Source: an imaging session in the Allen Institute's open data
# When an hour of flashes ends: inhibitory cells in the visual cortex of a fidgeting novice mouse

For an hour, most inhibitory neurons in this patch of primary visual cortex seemed almost indifferent to the stripes flashing in front of the mouse. Their activity followed the animal's small shifts of posture. Then the flashes stopped. About a second later a third of the cells began climbing to a level they had never sustained in that hour, and they were still there when the recording ended.

The stimulus may have been acting on them all along, as a steady brake. That is one of several signs here that inhibitory cells do not act as one. A second is a slow seesaw between cells that take over as the mouse settles and cells that stay active after it stirs. The cells that take over also carry a rebound that follows the flashes mainly when the animal is still.

## The cells and the mouse

Cortical inhibition comes from several families of cells. Parvalbumin cells inhibit the cell bodies of excitatory neurons, and somatostatin cells inhibit their dendrites. VIP cells mainly inhibit somatostatin cells, which inhibit them in return. Layer 1, just under the surface, has inhibitory types of its own, including neurogliaform cells. In this four-month-old male, all families were targeted with the calcium indicator jGCaMP8s. They cannot be told apart in the recording, so every family name attached to a group below is a guess.

Eight planes, from 30 to 312 µm deep, were imaged about 11 times a second. The topmost lay in layer 1 and the next near that layer's lower border. They yielded 506 cells, leaving out duplicates and cells near the drifting edge of the image. Activity is given as percent change in fluorescence from each cell's baseline. Light from the surrounding mesh of fibres, the neuropil, has been mostly subtracted. Where it matters I also give the result with all of it subtracted.

The mouse was at an early stage of learning to lick when a grating changes orientation. The grating appeared for 250 ms every 750 ms, 4,799 times in all, and switched 344 times between two orientations, which I take from their logged angles to be vertical and horizontal. Only about 20 s at each end of the session had no flashes.

The mouse was not doing the task. It answered 4 of 310 test changes, although it licked after all 34 free drops of water. It never ran either. Instead it fidgeted, in about 300 bouts that typically lasted 3 to 4 s and rocked its wheel through about 4 cm. The session therefore shows the circuit without locomotion and almost without earned reward.

## A third of the cells surge when the flashes stop

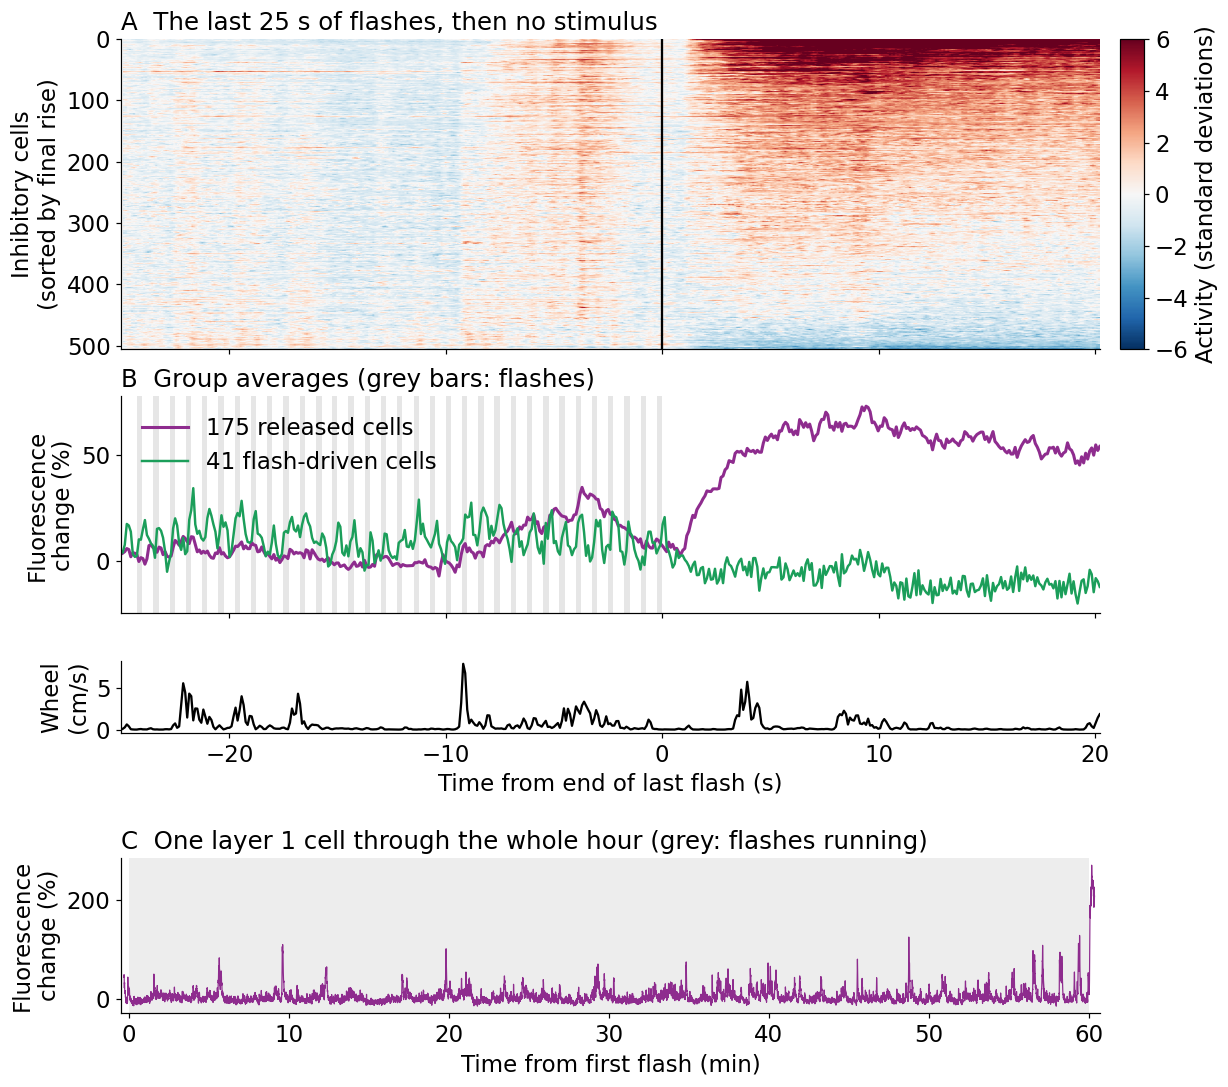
From 3 to 20 s after the last flash, 175 of the 506 cells (35%) were more active than in any equally long stretch of the preceding hour. With full neuropil subtraction the count was 154. These "released" cells averaged 58% above baseline, compared with 7% over the hour and 12% during fidgets.

The surge leaned toward the surface. It took in 42% of the cells shallower than 160 µm and 25% of the deeper ones, and was most widespread at 114 to 156 µm, where half the cells joined. The largest rises lay higher still. Ten cells rose by more than 150 percentage points, and seven of them lay in the topmost plane, in layer 1. The most extreme went from an hourly average of 5% to about 310%.

The climb began about 1.1 s after the last flash ended, or 0.6 s after the next was due. The usual half-second gap between flashes was thus too short to reveal it. Wheel movement does not explain it. The released cells were near 40% before the mouse made more than a tiny twitch, and they held 54% through the last seven seconds, when it was nearly still.

The cells also hinted at this before the task. Those most raised in the final blank tended to be raised in the opening blank (rank correlation 0.61), which argues against slow drift. When the flashes began, the released cells fell from 28% to 10% within a few seconds, although the mouse kept fidgeting. But over the whole opening blank they stood only 12 points above their task average, compared with 51 afterwards. Simple absence of the stimulus is therefore not the whole cause. Rebound from an hour of suppression, or arousal at the sudden ending, probably adds to it.

The surge happened once. The pupil was not available to measure arousal, and what the screen showed after the task was not logged, so a change in its brightness cannot be excluded. One bout of fidgeting and licking early in the session also set records, in 104 cells. In that bout, however, the cells that respond strongly to flashes rose on average with the others. At the end of the session they fell.

Other work supplies a possible mechanism. In trained mice, VIP cells are suppressed by familiar images and ramp up when one is omitted (Garrett et al., 2020, eLife). VIP and somatostatin cells prefer weak and strong contrast respectively (Millman et al., 2020, eLife). Somatostatin-expressing Martinotti cells also control sensory responses in layer 1 interneurons, as shown in auditory cortex (Abs et al., 2018, Neuron). My guess is that each flash renews an inhibition that lasts about a second and holds down both VIP and layer 1 cells. If so, it requires no skill at the task.

## The cells that the flashes drive strongly are few and mostly deep

The candidates for applying such a brake are a small minority. Only 41 cells (8%) rose by more than 5% with each repeated flash. They made up 17% of the cells deeper than 240 µm, 3% of those above, and none of those in the topmost plane. The two strongest, both in the deepest plane, rose by over 40% per flash. When the flashes ended, 34 of the 41 dropped below their task average, and none joined the surge.

The median cell's flash response was just 0.5%. With thousands of repeats even such ripples are detectable: 280 cells rose and 107 fell. Their sign is fragile, though, since full neuropil subtraction changed the split to 192 and 185. It is also an unreliable guide to what the stimulus does over longer times. Of the 175 released cells, 79 rose slightly with each flash and would ordinarily be called visually excited, and about half as many did so with full neuropil subtraction.

The depth gradient fits the known anatomy. Thalamic input is strongest near layer 4, and parvalbumin and somatostatin cells become more common below the top layers. The flash-driven cells probably belong to those two families.

## Small fidgets move nearly the whole population

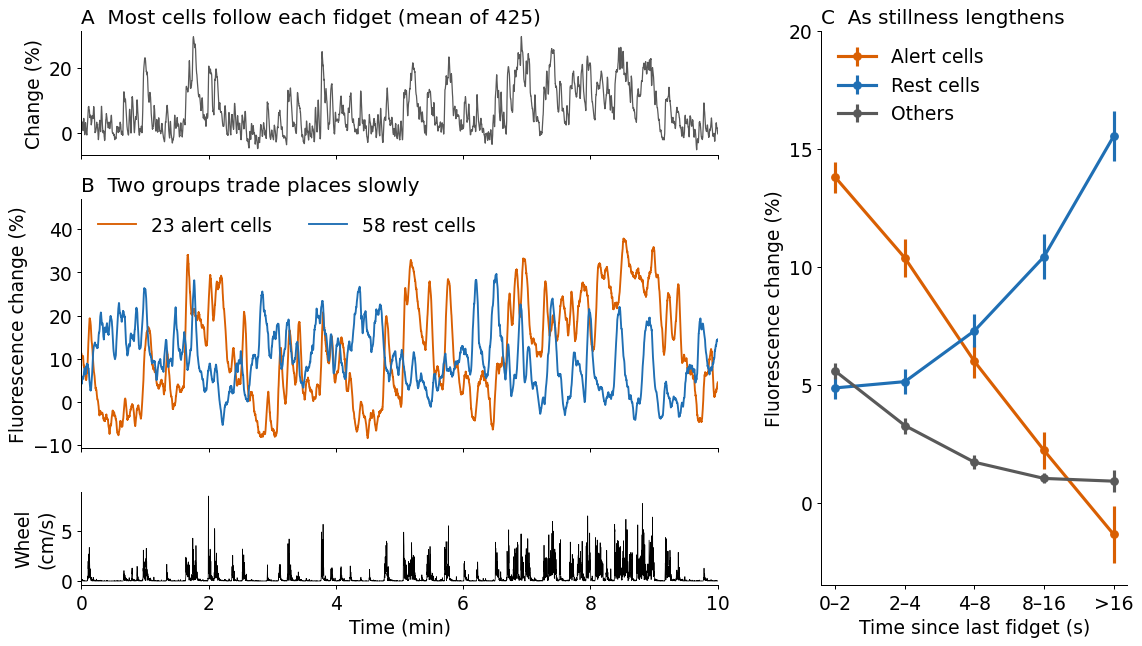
Wheel movement was accompanied by higher activity in 462 cells (91%) and lower activity in 19, judged against time-shifted movement records. With full neuropil subtraction, 393 cells still rose and about one in eight fell. Mean activity went from 3% in stillness to 13% during fidgets, and the step was the same far from any lick.

In held-out stretches of the session, movement predicted 19% of the median cell's variance. The timing and identity of the flashes predicted under 1%. Movement was the better predictor for 457 cells. That comparison cannot register a constant effect of the flashes, which is why the surge at the end comes as a surprise.

The rise was about half complete by the time the wheel clearly moved, and it lingered for seconds afterwards. Both features fit an arousal signal better than a mechanical jolt of the tissue. Acetylcholine and movement-related input from other areas are the usual candidates. The notable point here is how little movement goes with so large an effect.

## Two groups trade places as the mouse settles

Beneath this common rise ran a slower pattern, in which some cells went up as others went down. It carried 8% of the variance left after average stimulus responses were removed, against 34% for the common rise. It also persisted four times longer, about 18 s against 4.5 s. The cells at its two extremes, picked from the first half of the session, were 58 "rest cells" and 23 "alert cells". They are the ends of a continuum.

In the second half, the two groups crossed over as each pause lengthened. Just after a fidget, alert cells stood at 14% and rest cells at 5%. After more than 16 s of stillness, which the mouse reached 13 times, alert cells had sunk to −1% and rest cells had climbed to about 15%. Of the 58 rest cells, 54 rose. While the mouse was still, the groups were anticorrelated at −0.67, whereas random groups of the same sizes correlated at about +0.8. Including the fidgets, whose onset briefly lifts both groups, the figure was −0.29.

The groups were intermingled across the field but differed in depth. Rest cells had a median depth of 114 µm, with 12 in the topmost plane, though nine lay in the deepest. Alert cells had a median depth of 202 µm, and none was in the topmost plane.

A slow shift of focus could mimic a seesaw, but it should brighten a cell in one plane while dimming it in the next. Of 15 affected cells seen in two planes, 14 moved the same way in both. Neuropil does influence the correlation: with no subtraction it was only −0.09 during stillness and +0.39 overall. Yet the neuropil around the two groups correlated at +0.97, and the rest cells' uncorrected climb was about seven times that of their surroundings. The opposition belongs to the cells.

Inhibitory subtypes are known to differ in which brain state they prefer, in step with their acetylcholine receptors. Some neurogliaform, VIP, somatostatin and parvalbumin subtypes are most active in rest, although most VIP cells prefer running (Bugeon et al., 2022, Nature). This session adds a timescale: the handover starts within a few seconds of the last movement and is still progressing beyond 16 s. A fading neuromodulator could drive both groups in opposite directions, or alert cells could inhibit rest cells directly. Either way, a motionless mouse passes through a range of inhibitory states.

The two groups also bear on the final surge, in which 53 of the 58 rest cells rose above their task average. That alone does not rule out arousal, because most of them also rose in the early bout of fidgeting and licking. Alert cells are more telling. They gained about 13 points in that bout and nothing in the final blank, so the surge was not simply a larger version of it.

## In stillness, one flash produces three beats

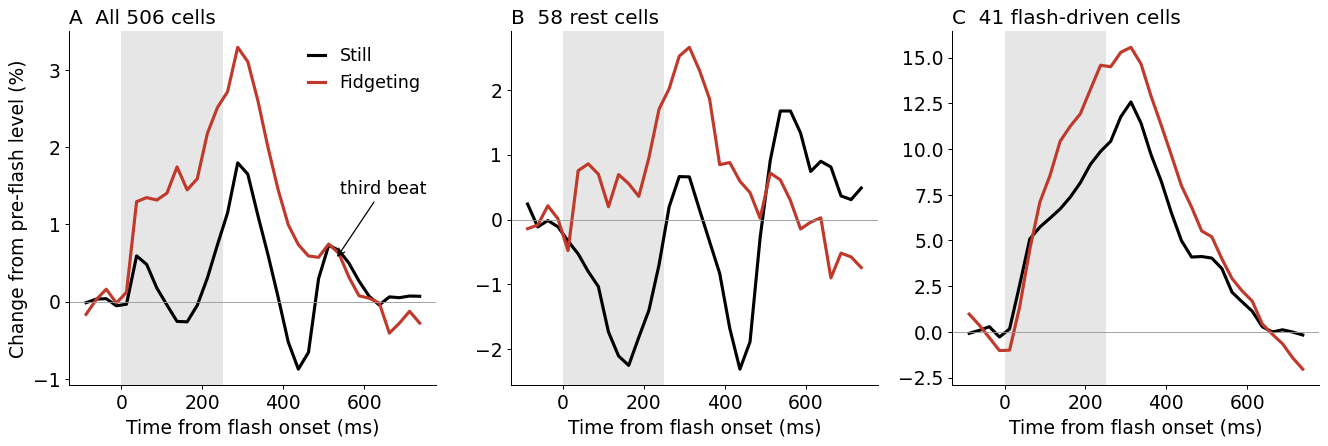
When the mouse was still, the population answered each repeated flash with three peaks, at about 40, 290 and 520 ms. The first follows the appearance of the grating. The second peaks just after the grating disappears, but starts to build at about 200 ms, while it is still on. The third comes in the middle of the blank, when nothing on the screen changes, so it cannot be stray light from the display.

From the preceding trough, this third beat rose by 1.1% on average. It was reliable in 268 cells, or 185 with full neuropil subtraction. It appeared in every quarter of the session, fading from 1.4% in the first to 0.8% in the last. During fidgets the peaks largely fused into one broad response. The same interval then showed a fall of 0.3%, and only 81 cells kept a reliable rise.

Rest cells carried the beat most strongly, at 3.0% against 0.9% in cells outside the seesaw. In stillness they dipped during the flash, recovered, dipped again and reached their highest point in the blank. During fidgets the dips vanished, leaving one main peak near 300 ms. The shape of their response thus depended on the animal's state. Flash-driven cells showed only a small shoulder at the time of the third beat.

The spacing corresponds to about 4 Hz. Visual stimuli are known to evoke 3–5 Hz oscillations in mouse visual cortex, particularly once they are familiar (Gao et al., 2021, Journal of Neuroscience). Reports differ on how much these depend on arousal. Here the dependence on movement was strong. Inhibition followed by rebound, in cortex or thalamus, is the probable cause.

The evidence stops short of a self-sustaining rhythm. The flash itself lasts exactly one 4 Hz cycle, and the next flash arrives when a fourth beat would. One rebound after the grating appears and another after it disappears would look the same. The first peak is also early for cortex, so absolute times may be off by a few tens of milliseconds.

## The circuit registers changes that the mouse lets pass

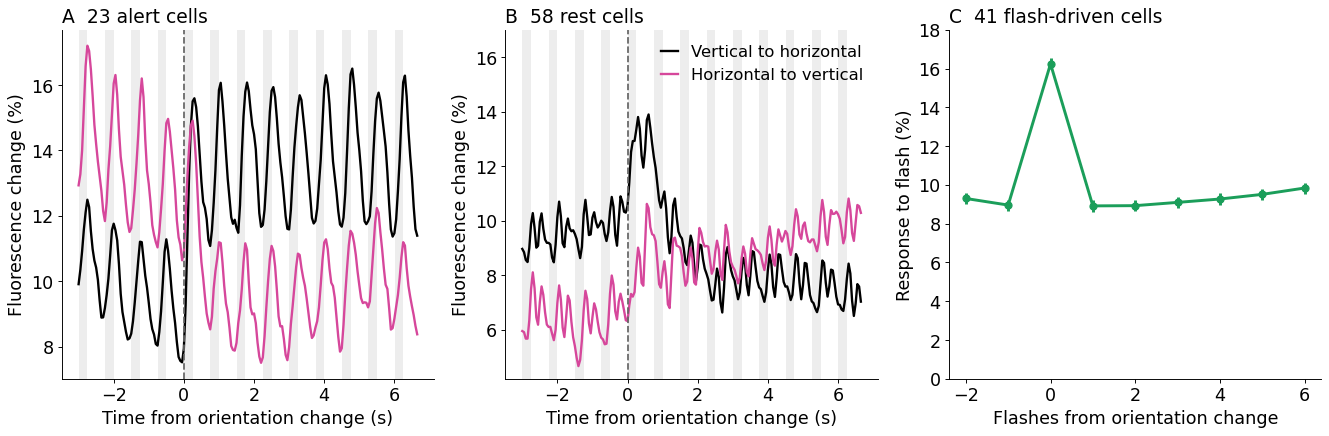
On the 306 changes that brought no water, flash-driven cells responded with 16%, against 9% for the flash before. Most of the enhancement was gone one flash later. That next response was back at 9%, but it rose from the still-fading tail of the change response, and allowing for this, roughly a quarter of the enhancement remained. Across the population, 184 cells responded more to the change and three responded less (99 and seven with full neuropil subtraction). The extra activity emerged about 90 ms after onset and was present when the mouse stayed still. Wheel movement increased only marginally after these changes.

The simplest mechanism is adaptation. Inputs tuned to the repeated orientation weaken, the new orientation recruits fresh ones, and the first exposure does most to weaken those in turn. Nothing here requires a prediction. The two directions were unequal, however. The population response was 4.0% for a switch to horizontal and 2.1% for a switch to vertical, although repeats of either gave about 1.2%.

The grating's orientation could be read from the population on 97% of held-out flashes, and on 96% of those in stillness. The mouse's failure to respond was therefore not for want of a signal in this part of cortex.

## The grating itself nudges the seesaw

Alert and rest cells were identified without regard to the stimulus, yet as groups they favoured opposite orientations. Alert cells averaged 14.6% during runs of horizontal gratings and 10.5% during vertical ones. Only about two thirds of them leaned that way, and seven that were also flash-driven supplied about half the difference. Rest cells averaged 7.4% and 9.0%, a smaller difference that was shared by four in five of them and was larger in the second half of the session. The remaining cells showed no net bias, and the mouse moved equally under both orientations. In all, orientation accounted for only about 3% of the variance in the balance between the two groups.

Both groups adjusted within a few flashes of a change. Rest cells first rose with the burst that the whole population gives to a new horizontal grating, and took about 2 s to show their preference. Setting that burst aside, alert cells reflected the new orientation after about half a second and rest cells after a little over a second, a gap too uncertain to show that one group drives the other. My guess is still that the rest cells' preference for vertical is second-hand: horizontal gratings drive some alert cells harder, and these suppress them. Differently tuned excitatory inputs would explain it equally well.

Orientation was not all that the cells distinguished. Each orientation came in two versions half a turn apart, which presumably places the light and dark bars differently. About as many cells told these versions apart (195) as told vertical from horizontal (181). The population identified the version on 99.6% of held-out horizontal flashes and 96% of vertical ones. Inhibitory cells are often described as pooling their neighbours indiscriminately. Here they seem to retain where the bars fall, probably because cells in so small a patch share one region of visual space.

## What this suggests

In this one mouse, the inhibitory population rose together with fidgets, but over longer times it divided. Stillness, the end of the flashes and, weakly, vertical gratings each favoured the mostly superficial rest cells. Recent movement and, weakly, horizontal gratings favoured a smaller, deeper group. Competition between somatostatin cells and the VIP and layer 1 cells they inhibit could account for the surge. It fits the seesaw less neatly, since most VIP cells prefer arousal to rest, and the recording shows no connections and no cell identities. That account makes a testable prediction: pauses of two seconds or more inserted into the flash train should release the same superficial cells each time, and silencing somatostatin cells should release them while the flashes continue.

